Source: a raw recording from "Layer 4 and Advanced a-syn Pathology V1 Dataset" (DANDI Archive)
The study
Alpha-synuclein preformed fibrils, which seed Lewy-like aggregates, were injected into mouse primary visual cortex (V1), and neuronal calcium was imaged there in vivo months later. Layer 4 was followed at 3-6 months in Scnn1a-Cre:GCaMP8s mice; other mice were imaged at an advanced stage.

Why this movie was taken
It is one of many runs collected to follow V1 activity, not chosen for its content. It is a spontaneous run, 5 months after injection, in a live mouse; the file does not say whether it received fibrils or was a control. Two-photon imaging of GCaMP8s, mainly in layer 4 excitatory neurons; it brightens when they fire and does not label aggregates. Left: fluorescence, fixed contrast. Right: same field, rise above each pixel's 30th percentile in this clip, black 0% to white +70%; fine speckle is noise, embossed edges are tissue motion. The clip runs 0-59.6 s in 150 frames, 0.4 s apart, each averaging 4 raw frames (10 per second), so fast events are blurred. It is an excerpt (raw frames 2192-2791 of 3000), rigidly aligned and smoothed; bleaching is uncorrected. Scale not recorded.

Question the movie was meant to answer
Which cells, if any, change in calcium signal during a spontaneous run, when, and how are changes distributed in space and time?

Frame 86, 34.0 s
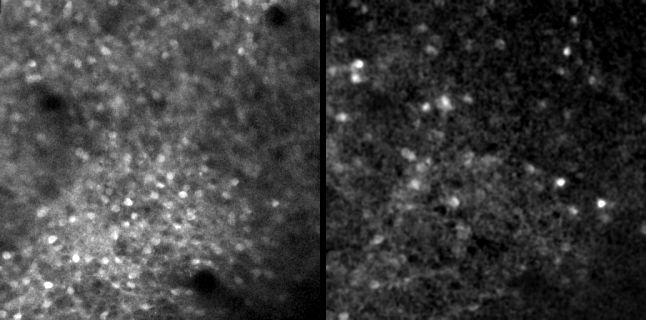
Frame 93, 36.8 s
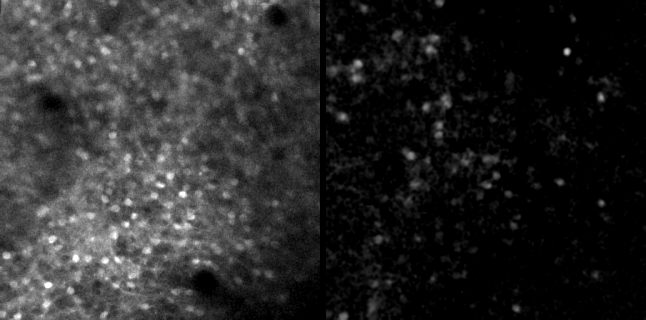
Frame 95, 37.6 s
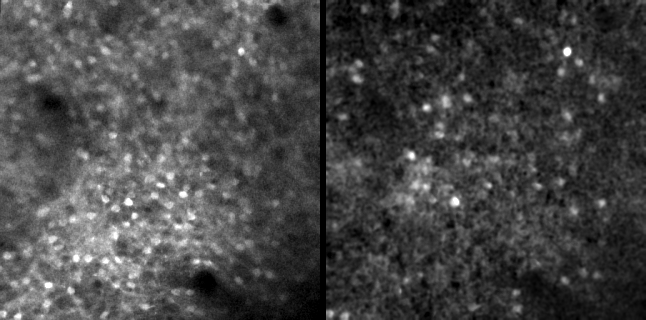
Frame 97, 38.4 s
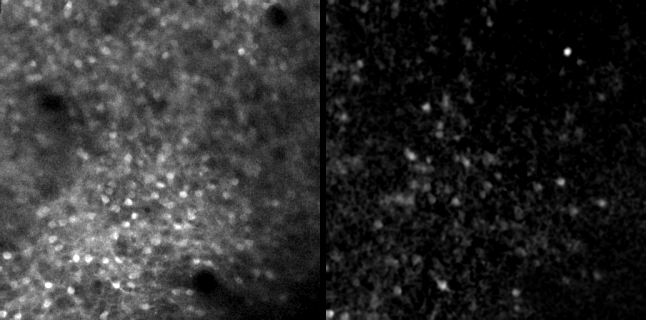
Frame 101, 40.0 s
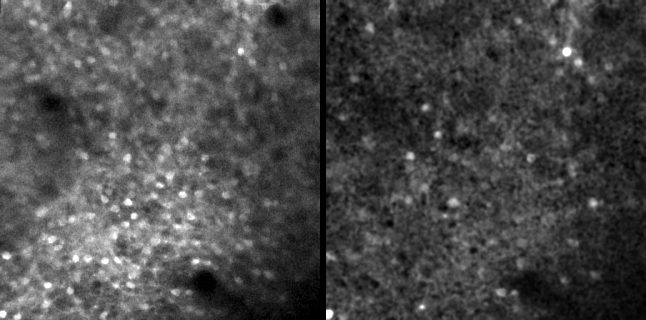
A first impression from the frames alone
A local group of neighbouring somata stays co-active for several seconds, then partly reappears about 12 s later. Seen: an elongated margin soma, two somata above it and the lower cell of a vertical pair are raised together across most sampled frames from 34.0 to 38.8 s (the margin soma already at 32.0 s). They persist at 36.8 and 38.8 s, when the neuropil is nearly dark. Sites at the same places return weakly at 51.6-56.0 s, but not all in one frame. Known: recurrently connected excitatory cells can be recruited repeatedly as groups. Inference: this could be a local ensemble with shared input or mutual excitation, a spatial structure the notes split into separate cells. The second appearance is weak and the grouping was picked by eye.

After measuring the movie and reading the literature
Neighbouring cells lit during a field-wide active spell
Three neighbouring nerve cells in mouse visual cortex brightened together for several seconds, but so did 30 other detected sites, 22 of them farther away, and the later weak return is not a clear repeat of the same group, although two of the cells may be linked.

Layer 4 cells in visual cortex are active even without a stimulus, and activity in many cells rises and falls together. The question was whether a patch of neighbours at the edge of the bright region did something more specific: stay on together for seconds, then return as a group. Three tests needed for that claim could not be made: recurrence over all 3000 raw frames, the same cells in another run (the fields differ), and comparison with behaviour, which is not stored.

The first event is real for three of the four cells. The margin soma and two cells above it rose 35-40% in frames 86-98, with or without neuropil correction. The lower cell of the pair rose 17% and had its main event later, near frame 107. The image moved at most 0.45 pixel.

The event was not confined to the patch. Of 279 sites, 33 rose by more than 15%, none fell, and 22 of the 33 were more than 70 pixels away. Active cells were as correlated at long range as at short range. Near the group 7 sites were up against 2.5 expected; a field-wide scan finds this by chance 14% of the time, though two variants gave p = 0.046. The scan cannot exclude a small cluster: it missed three planted cells and was borderline for five.

The return is weak and split in time: three cells peaked at frames 130-131, the margin soma at 140, and the pair cell hardly exceeded neighbouring frames. Clustered activity then lay at the right of the field.

Some evidence goes the other way. The margin soma and one upper cell stepped up together at frame 79. The four cells share fluctuations outside the event (r = 0.38). One regression removes this but may over-correct; a second, using unselected distant cells, leaves three of six pairs unusually correlated. With slow drift removed, only one of six pairs, the two upper cells, is linked in both halves. They are close enough for overlapping neuropil rings to contribute. A local pair is therefore possible; a recurring group of four is not supported.

Processing could contribute but is unlikely to have created the event. Averaging four raw frames hides fast order and can make separate spikes look like one sustained event. The per-clip baseline changes how many sites count as active, 33 to 55 across settings. The 60-second excerpt limits any recurrence test.

Spontaneous coactivity in V1 with a weak distance gradient is already published. Higher activity levels in fibril-seeded cortex are too, but nothing here links the event to fibrils. What triggered the spell is unknown.

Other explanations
1. Weak local coupling on top of the field-wide spell. For: U1-U2 residuals (1 of 6 pairs in both halves); 7 sites up against 2.5 expected; all-pair correlation falls from 0.172 (7-20 px) to 0.117 (150-300 px). Against: scan p = 0.14; U1 and U2 are about 21 px apart, so their neuropil rings overlap and imperfect subtraction could correlate them. 0.19.
2. A specific recurrent four-cell ensemble, as proposed. For: raw recurrence above shifts; M-U1-Pl residual links before drift removal. Against: U2 does not share these, Pl has its own timing, the return is split, links change between halves. 0.07.
3. Motion or axial shift. For: global brightness wavers, embossing in some frames. Against: sub-pixel shift, 0 of 279 sites down, staggered starts. 0.03.
4. Neuropil contamination of the first event. Against: it survives weight 1.0. 0.03.
5. Fibril-driven hyperactivity: not testable, since injection is unknown and aggregates are unlabelled.

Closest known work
Nearest: PMC4338011 (opened in passages). Same: spontaneous calcium correlations in mouse V1 weaken slightly with distance (awake r = -0.061). Differs: healthy mice, no episode followed, much lower mean correlation.
PMC8376248 (opened in passages). Same: coactive ensembles in spontaneous activity of awake mouse V1, tested against circular shifts. Differs: layer 2/3, repeated sessions, no fibrils.
PMC8643497 (opened in passages). Same: fibril model, raised spontaneous activity. Differs: layer 2/3 of S1; correlation raised during whisking, not when stationary; here group and behaviour are unknown.
PMC5030095 (opened in passages). Layer 4 V1 locomotion modulation depends on context, excitatory cells largely non-responsive in darkness; a lead on cause only, partly against a running account.
Left as new: nothing established; only one possible local pair in one clip.

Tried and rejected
Motion or axial shift. Neuropil bleed-through as cause of the first event. Moran's I: no clustering in frames 86-98 (z 0.6); z 2.9 for the window starting at 73 (not followed up), 3.2 and 2.5 at 127 and 133. The return-window clustering comes from the right of the field and weakens to p = 0.06-0.39 once a linear gradient is removed. Field matching to two 1085 runs failed. Comparison with best-correlated local groups is not used, since each control was maximised. Many pair tests were run without multiple-comparison correction. rec_16239389 was not opened.

